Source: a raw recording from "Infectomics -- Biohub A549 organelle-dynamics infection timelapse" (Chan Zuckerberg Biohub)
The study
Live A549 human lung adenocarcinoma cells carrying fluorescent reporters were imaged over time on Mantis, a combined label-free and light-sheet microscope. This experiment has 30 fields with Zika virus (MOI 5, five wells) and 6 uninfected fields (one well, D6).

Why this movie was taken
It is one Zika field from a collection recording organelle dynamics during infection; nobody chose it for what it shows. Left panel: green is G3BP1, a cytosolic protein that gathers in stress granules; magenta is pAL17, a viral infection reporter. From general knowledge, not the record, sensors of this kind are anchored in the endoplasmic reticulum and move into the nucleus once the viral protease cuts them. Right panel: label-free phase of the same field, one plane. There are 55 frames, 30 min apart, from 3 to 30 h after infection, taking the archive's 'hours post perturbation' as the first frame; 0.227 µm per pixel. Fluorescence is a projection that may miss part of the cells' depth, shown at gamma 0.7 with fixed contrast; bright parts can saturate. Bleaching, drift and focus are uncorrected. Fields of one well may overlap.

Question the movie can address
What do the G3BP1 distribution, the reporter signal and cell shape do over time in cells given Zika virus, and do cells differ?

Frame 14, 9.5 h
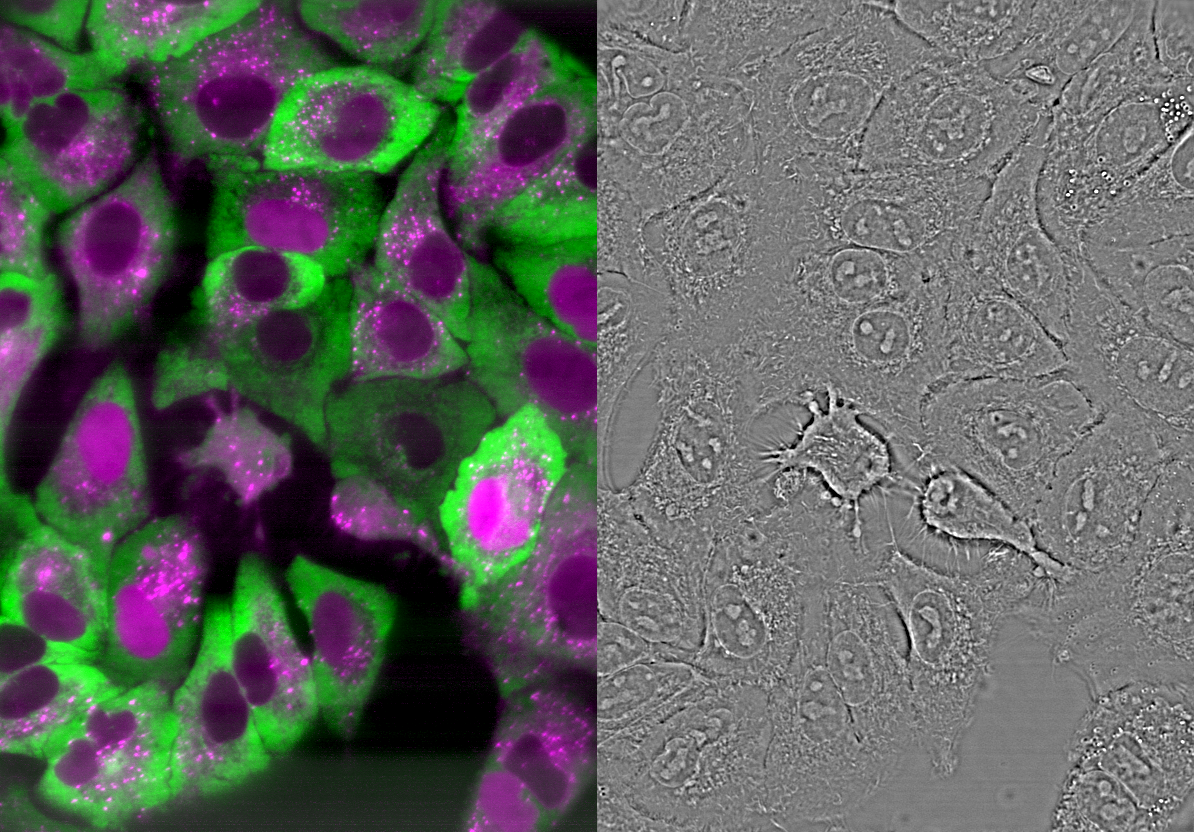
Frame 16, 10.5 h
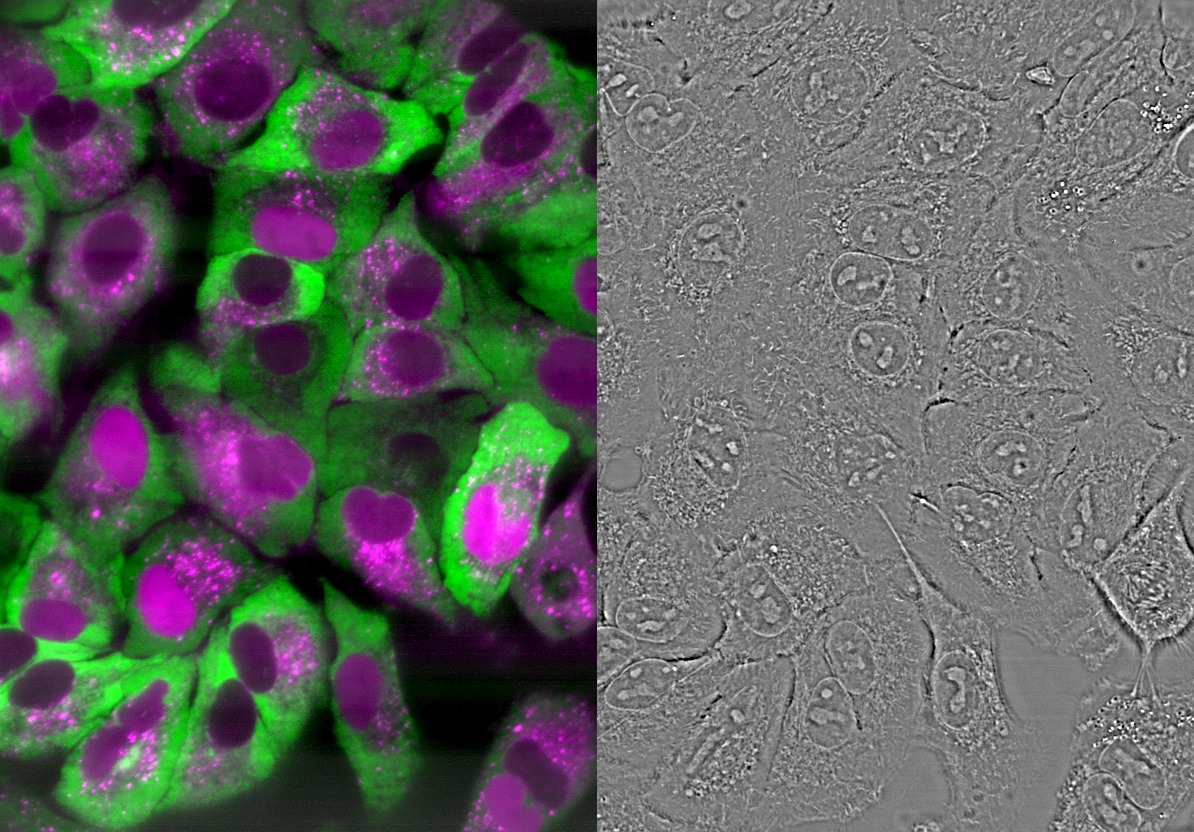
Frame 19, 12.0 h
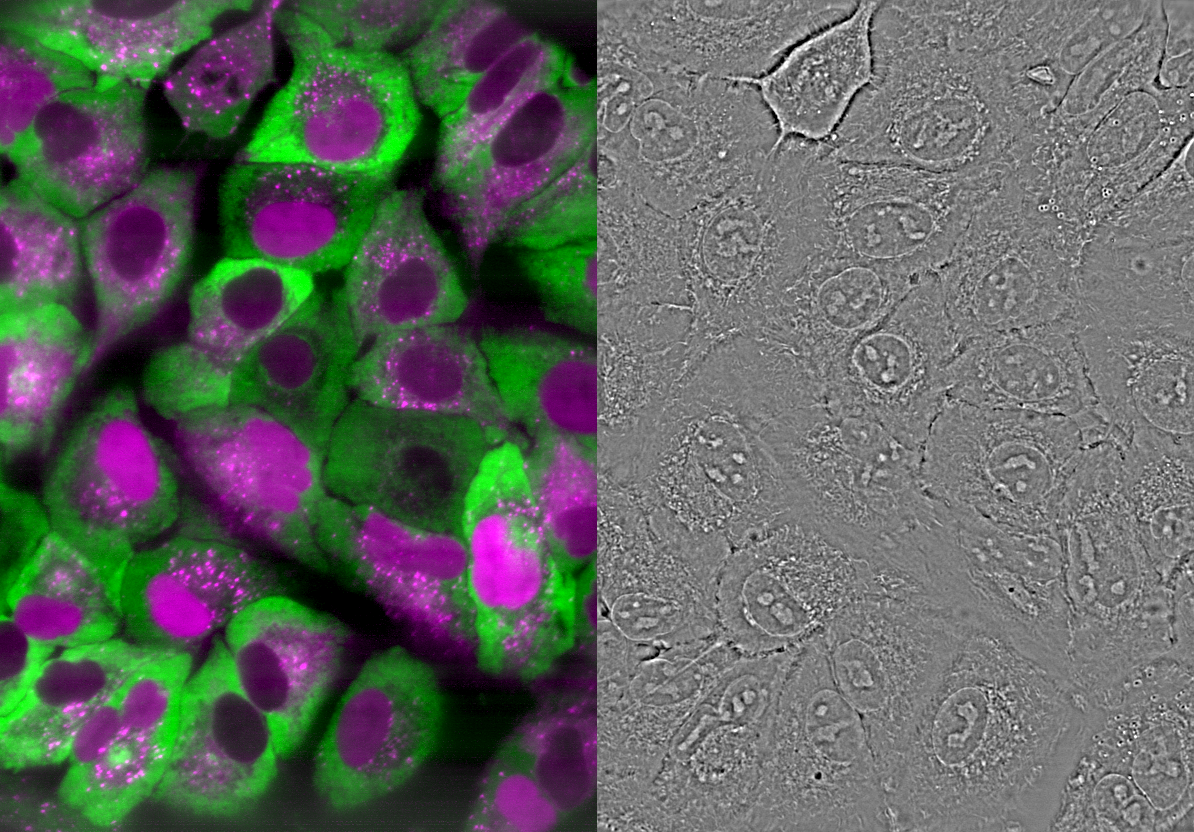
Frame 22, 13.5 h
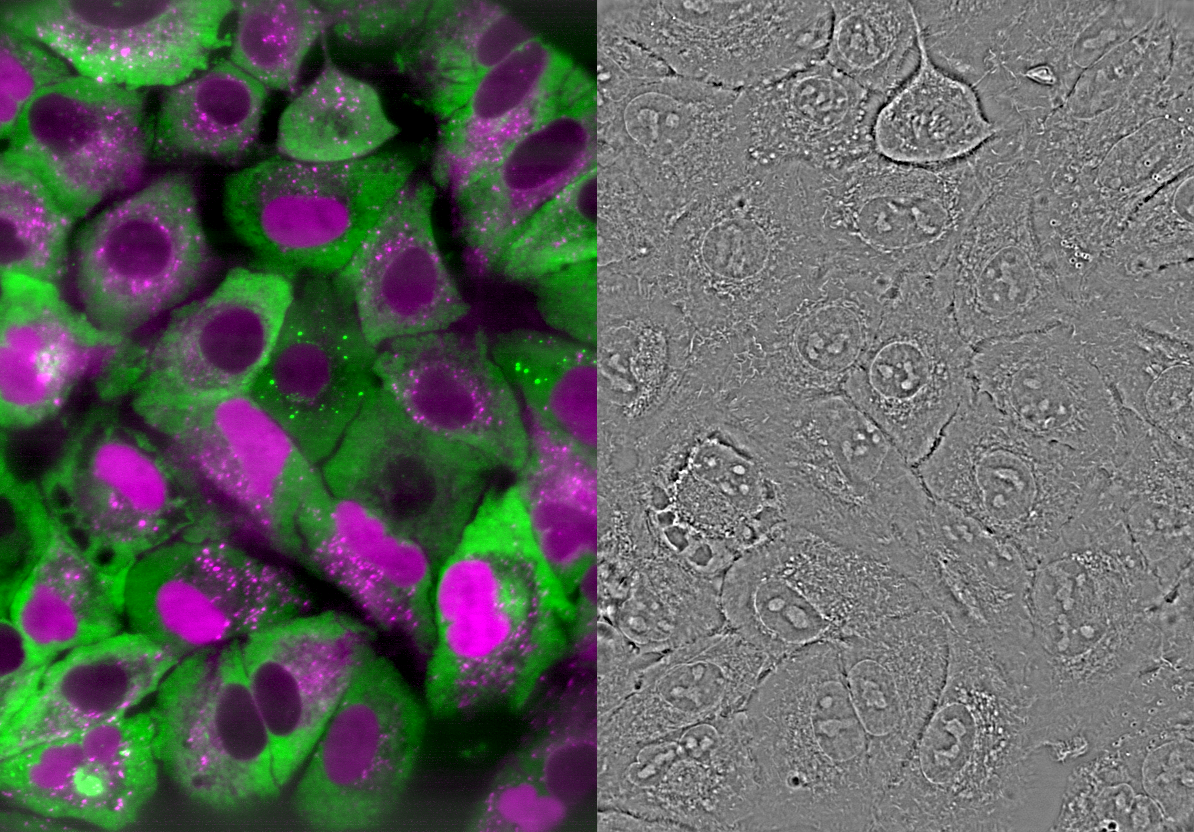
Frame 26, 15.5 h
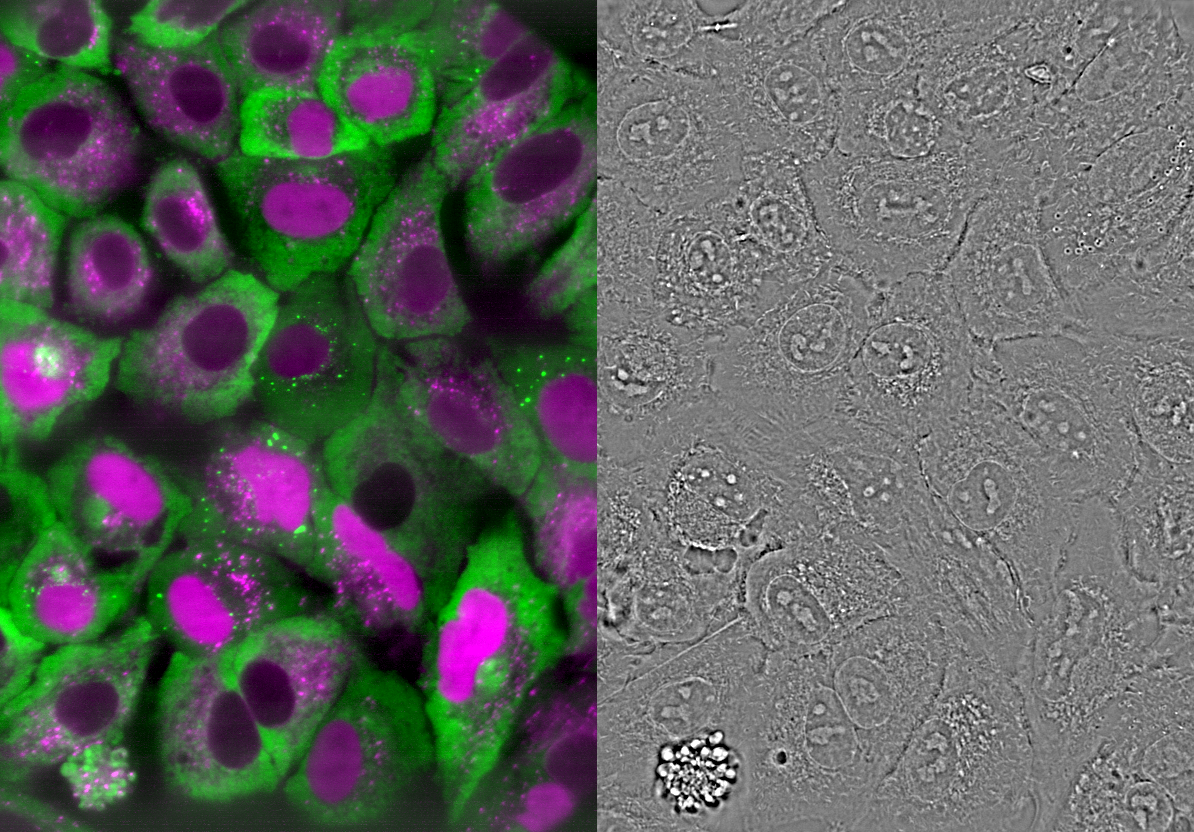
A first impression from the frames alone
Sister cells share the whole course: reporter gain, large G3BP1 foci, foci loss and death. Seen: one mother divides at about 9.5 h. Following the daughters through 10.5, 12, 13, 13.5 and 15 h leads to the two cells that the notes treat only as neighbours. Both nuclei brighten for pAL17 over the same hours. Both later carry unusually large G3BP1 foci, many near their mutual contact at 16-16.5 h, and both lose them by 17 h. One has blebbed by 17.5 h and the other contracts at 18 h and blebs by 18.5 h. Neighbours with similar reporter levels follow very different schedules. Established: sister cells often share protein content, and apoptosis timing can be correlated between sisters. Inference: the mother was infected before mitosis, so inherited viral load and host state set the timetable. This lineage view may explain part of the cell-to-cell variation that reporter level and granules do not. It is one pair, and contact or shared surroundings could also synchronise them.

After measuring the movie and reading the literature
Zika-infected sister cells match in reporter, less in death
Two sister cells born during Zika infection light up an infection reporter together, then form protein clumps and die about an hour apart, but only 2 of 11 sister pairs with a death died that closely, and an unrelated neighbour formed clumps at the same time.

The general claim, that sister cells share the whole course of infection, fails its count here: of 11 sister pairs with at least one death, 2 died within 1 h of each other, 5 within 2 h, and in 5 the second sister was still alive when last seen. A test of sister gaps against unrelated deaths gave P=0.07 and leaves out those 5. Neighbours matched for reporter level and contact, and survival analysis with censoring, were not tested.

The pair itself is real. The mother enters mitosis at 9 h and two bridged daughters are seen at 9.5 h. Her nucleus showed no reporter rise beforehand. Both daughters then brighten, from 0.27 each to 0.75 and 0.65 by 14.5 h, while a dark touching neighbour stays below 0.1. Both form a short burst of large G3BP1 foci and die by blebbing. They are staggered: A has foci at 15-16 h and is blebbed at 17.5 h; B has most at 16-16.5 h and is blebbed at 18.5 h.

One neighbour weakens the lineage reading. N1, touching but not a sister, with a similar reporter level, forms foci at the same frames as A, yet dies about 5 h later. Foci onset does not single out kinship.

Reporter level is what sisters share best. Four hours after birth they were more alike than the median nearby cell in 10 of 11 pairs; the pooled log ratio was 0.24 against 0.72 (P=0.003). The exception, B6-2, differed 2.5-fold, and in M4 and C6-1 several neighbours were as close. Equal partition of the sensor, or simply both sisters being infected or not, could explain this. Inherited viral load is untested.

Foci were seen in both sisters of three pairs and in one sister only of two. B5-3 formed foci together but died 3.5 h apart. B5-2, whose cells had moved apart and died 0.5 h apart, is the best case for inheritance, but its mitosis is not clearly seen; B5-4's survivor was not securely tracked. In C5 and C6 unrelated deaths were just as close. One uninfected field showed no obvious foci or deaths.

The projection could misplace foci where cells overlap (7 lie on the A/B midline at 16 h) and add cytoplasm to nuclear readings, and 30-min sampling limits a 1 h lag. It could not create the division or deaths, which phase also shows. The pair was selected because it matched.

Nearest opened work: sister death times correlate under vincristine (PMC6303304), and adenovirus susceptibility is heritable in A549 clones (PMC11542551). What is left as new is a small description of sister pairs under Zika, not a rule. The record has no paper.

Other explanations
1. Inherited viral load and host state set the whole timetable (first reader): about 15-20% as a general rule. For: reporter match; focal pair; B5-2, apart in space, 0.5 h between deaths. Against: 5 pairs with a survivor; B5-3 shares foci onset (frames 17-18) but dies 3.5 h apart; B5-2's mitosis is not clearly seen.
2. Contact or shared surroundings: about 40% as a contributor to foci timing. For: N1 forms foci with A; in C6 a non-sister touching the C6-1 pair shows foci in the same hours; sister gaps in C5 and C6 match unrelated gaps (58% of other deaths as close). Against: N1 outlives A by about 5 h; the dark touching cell shows no foci.
3. Selected coincidence: plausible. The pair was picked because it matched; 17% of other deaths in the movie fall within its gap.
4. Trivial reporter inheritance or shared infected/uninfected status: not excluded. The neighbour set mixes dark and bright cells, so part of the sister similarity may only say that both sisters are infected or both are not.
5. Imaging artefact: unlikely for lineage and death, which are seen in both channels. Possible for details: the projection can put foci of overlapping cells on one another and cytoplasm over nuclei.
(Rivals overlap, so the figures do not sum to 100.)

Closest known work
Nearest opened: PMC6303304 (passages): leukaemia cells under vincristine; sister time-to-death strongly correlated. Same: sisters correlated in time of death. Differs: drug, not virus; no granules.
PMC11542551 (opened, a check, passages): clonal A549 populations keep heritable high or low adenovirus susceptibility for at least 9 weeks. Same cell line, inherited state. Differs: clones not sister pairs, state precedes infection, DNA virus.
PMC5850402 (opened, a check, passages): Zika NLS-GFP protease reporter in live A549; nuclear signal from 8-9.5 h; reporter-to-apoptosis time measured. The passages read have no sister analysis.
PMC6613768 (opened; abstract): Zika limits stress granules, by fixed staining. No lineage in what was read.
Abstract only: PMC6418128, sister cells share transcriptional activity in uninfected mouse stem cells; PMC6039982, pedigree correlations in toxin-treated A549.
Left as new: only the description of reporter, G3BP1 foci and death in sister pairs under Zika, in a small sample.

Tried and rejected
Automatic death detection from phase roughness flagged ruffles, edges and mitoses (75 events in the main movie); dropped. Death times and the list of non-sister deaths are visual and not exhaustive, so P=0.07 is indicative. Automatic tracks drifted for the focal pair, N1, N2 and several late pairs; focal positions were placed by hand, other pairs used to the last frame judged valid. A first foci counter took in neighbours' granules and was replaced by a stricter one with N1 and the dark cell included.
Measurements against my own reading that sisters share reporter level: in B6-2 sisters differ 0.20 versus 0.51 and 6 of 10 neighbours are closer; B5-7 differ 0.15 versus 0.32; M4 0.23 versus 0.14, with 5 of 12 neighbours closer; C6-1 has 3 of 6 neighbours closer. Neighbour nuclei come from imperfect segmentation and are not matched for infection or contact; a test restricted to reporter-positive cells was not run. Divisions were chosen by eye; edge divisions were skipped.
Measurements against my doubt about death timing: both B5 pairs' gaps and the focal gap fall in the lower 0-30% of other gaps in their movies.

